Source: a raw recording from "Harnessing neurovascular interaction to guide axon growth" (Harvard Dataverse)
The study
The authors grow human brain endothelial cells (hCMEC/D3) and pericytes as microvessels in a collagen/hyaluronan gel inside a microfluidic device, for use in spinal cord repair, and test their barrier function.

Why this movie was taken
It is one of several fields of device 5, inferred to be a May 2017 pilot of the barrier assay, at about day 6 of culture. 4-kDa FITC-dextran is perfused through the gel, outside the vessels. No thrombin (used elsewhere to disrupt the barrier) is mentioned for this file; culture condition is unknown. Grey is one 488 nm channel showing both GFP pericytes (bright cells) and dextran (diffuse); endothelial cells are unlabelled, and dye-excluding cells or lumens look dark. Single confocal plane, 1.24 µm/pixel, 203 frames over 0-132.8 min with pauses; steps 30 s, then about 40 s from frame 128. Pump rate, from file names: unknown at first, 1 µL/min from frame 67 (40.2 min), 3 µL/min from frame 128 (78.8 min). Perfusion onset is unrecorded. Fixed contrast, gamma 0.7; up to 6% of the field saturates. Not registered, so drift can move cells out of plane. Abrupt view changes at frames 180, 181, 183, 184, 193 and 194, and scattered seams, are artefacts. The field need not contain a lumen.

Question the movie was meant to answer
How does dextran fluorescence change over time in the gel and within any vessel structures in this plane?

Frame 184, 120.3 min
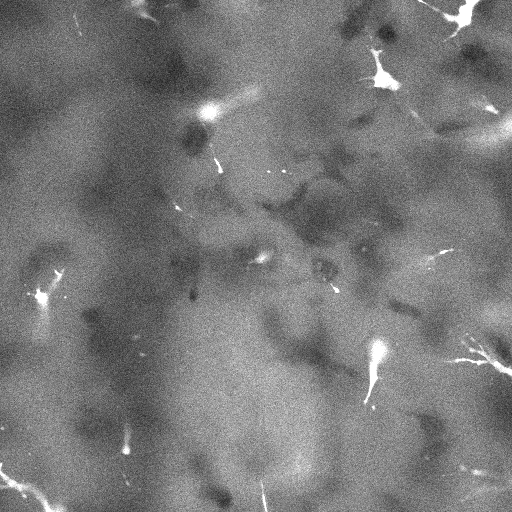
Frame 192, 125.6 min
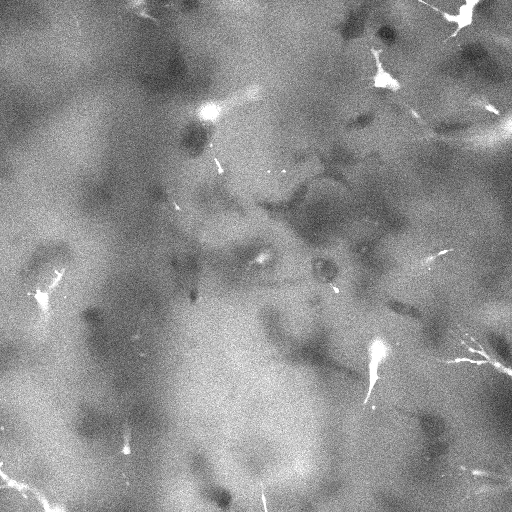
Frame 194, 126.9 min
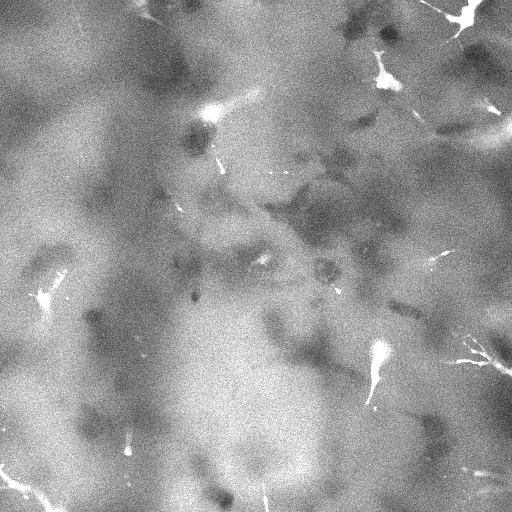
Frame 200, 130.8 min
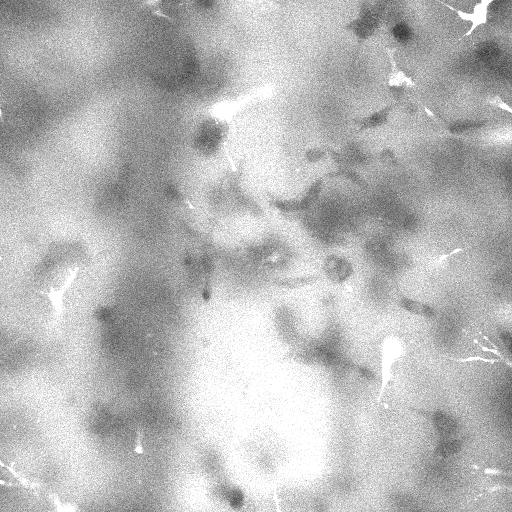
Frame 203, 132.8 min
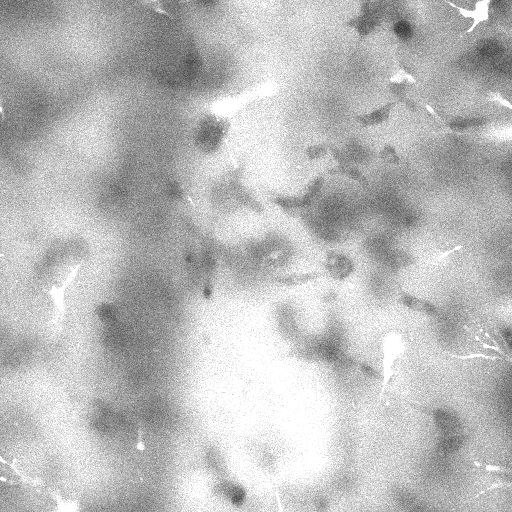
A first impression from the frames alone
A second dextran wave enters from the opposite side and reverses the gradient. The frames show slow loading from the forked pericyte's side, a near plateau, then fast brightening that starts at the far edge and reaches the edge pericyte last. The notes put its half-way point across about 550 µm in about five minutes, roughly twice what diffusion would cover, so flow through the gel is likely (inference). No pump change is recorded at that time. Possible causes are a delayed 3 µL/min supply reaching the other channel, a pressure reversal, or a new interstitial path opening through the matrix.

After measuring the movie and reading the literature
Sudden dye flow across gel reverses its gradient
After almost two hours of slow dye loading, four of four imaged fields of one device began to brighten quickly in the same minute; in this field the new dye came from the side opposite the first loading, probably because fluid began to flow through the gel, for a reason nobody recorded.

Two things come first. The cause cannot be tested: there are no pump or inlet logs, and this is one event in one device. And in this field alone, the transport fit does not separate flow from fast diffusion (rms 0.057 with flow, 0.058 without).

The observation itself is real. Dextran first enters field 06 slowly from its right; the right edge reaches 30% of early loading about nine minutes before the left. From about 117 minutes a faster rise moves left to right. After registration, with each block divided by its own earlier level to remove static shadows, the time to a 20% rise forms a plane across the field (R2 0.95, 0.91 um/s), in the same order in 14 of 14 rows. The same kind of timing map finds the opposite direction early on, a positive control. Crossing takes about ten minutes.

The event is not local. Four of four fields brighten at about 117 minutes, fields 02 and 03 clearly between 116.6 and 117.3. Reversal is particular to field 06: in two of two other testable fields the second rise comes from the same side as the first. So nothing shows the supply swapping sides; field 06 had been loaded from its right by an unknown route.

Flow is the best explanation. With diffusion fixed at 100-150 um2/s, fitted flow rises from 0.4-0.5 to about 2.9 um/s in field 02 and from 0.9 to about 5.4 in field 03, and no-flow fits are worse in both. In field 06 it changes sign, from about -0.3 to +1.2 to +1.5, conditional on that diffusion value. The paper states 3 um/s in culture.

Several results count against a tidy story. Free fits are poorly determined, and an earlier version failed. The right edge stalls and begins to fall by 114.3 minutes, before the surge, so its dip may be drift or an earlier start. Gel structures shift 4-5 pixels at onset in three of three fields, but similar steps at about 69 and 99 minutes brought no dye surge.

Could processing have made it? Frames are single confocal planes, not projections. Saturation is below 1% until frame 191; wrong-plane frames were excluded or flagged. Normalising could bias sizes, but the raw column medians also flip. Joined files matter: onset falls at the start of a new file, so an unlogged change between files is possible, though a gain change cannot raise one side and lower the other.

Flow measured from dye and flow of either sign in gels are published, as are slow pump responses. What is left is a caution for barrier readings spanning this moment.

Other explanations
(a) Delayed 3 uL/min supply through compliance: about 35%. For: no step-up in slope after 78.8 min (field 02 0.0033 to 0.0029/min, field 03 0.0022 to 0.0018, main 0.0038 to 0.0037). Against: abrupt onset; also the main slope did rise to 0.0049 at 100-110 min, which overlaps a sample shift.
(b) Blockage or bubble clearing, handling or an unlogged pump change: about 40%. For: abruptness; recording is in short files after 109.6 min and onset falls at the start of one. Against: no record.
(c) New path opening in the matrix: about 8%. For: nothing specific. Against: same minute in 4 of 4 fields; no crack or bright channel seen in the frames viewed.
(d) Gain or laser change: below 2%. Left rises while right falls in one image.
(e) Focus or stage drift alone: below 5%. Drift is real, and could produce the right-side dip of a few per cent; it cannot easily give an ordered doubling. Fields 02 and 03 stay flat during the later 13-15 px drift, but they had reached plateau, so this is weak evidence.
(f) Diffusion into field 06 from a newly filled left side: about 15%. Fits as well as flow if effective D is about 400; a no-flow early fit in the same field gives D 274. It still needs something to fill the left suddenly.
(g) Cell-driven barrier change: about 1%; not tested.

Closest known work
Nearest: PMC8969162 (opened at passages). Same: flow speed through a tissue from a dye kymograph and a one-dimensional advection-diffusion equation. Differs: mouse aortic wall, pressures imposed, 0.2-0.4 um/s, no reversal in the passages read.
PMC7617951 (opened at passages): collagen-gel chip with controlled pressure and Peclet numbers from -10 to +10, so flow of either sign is known; flow is deliberate and the solute is CCL19.
PMC10673418 (opened at passages): syringe-pump systems can take seconds to hours to reach steady flow; no gel or dye front.
PMC7231304 and PMC7281095 (listed only, checks, not opened): air bubbles or air compliance alter syringe-pump flow.
PMC6379421 (opened): source.
Left as new: only that this event happened in this unpublished pilot device; the transport itself is textbook.

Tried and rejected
First advection-diffusion fit: tie between flow and no flow in field 06, unphysical values in fields 02 and 03. Repeated with a measured profile and an early-phase comparison: flow favoured in 2 of 2 other fields, still a tie in field 06.
Rate-over-gradient speed: about 3-5 um/s in fields 02 and 03, but meaningless in field 06 once the gradient passes zero, and wrong-signed in field 02 at plateau.
Whole-field front in field 02: not found, 20% rise almost simultaneous (R2 0.26).
Displacement as a sign of pressure: other steps of similar size had no surge; column values did not give a clean strain pattern (2.8-4.4, 3.0-4.8, 3.4-5.8 px).
Right-side dip as proof of carried fluid: weakened, decline begins by 114.3 min.
Pump and inlet logs not available.

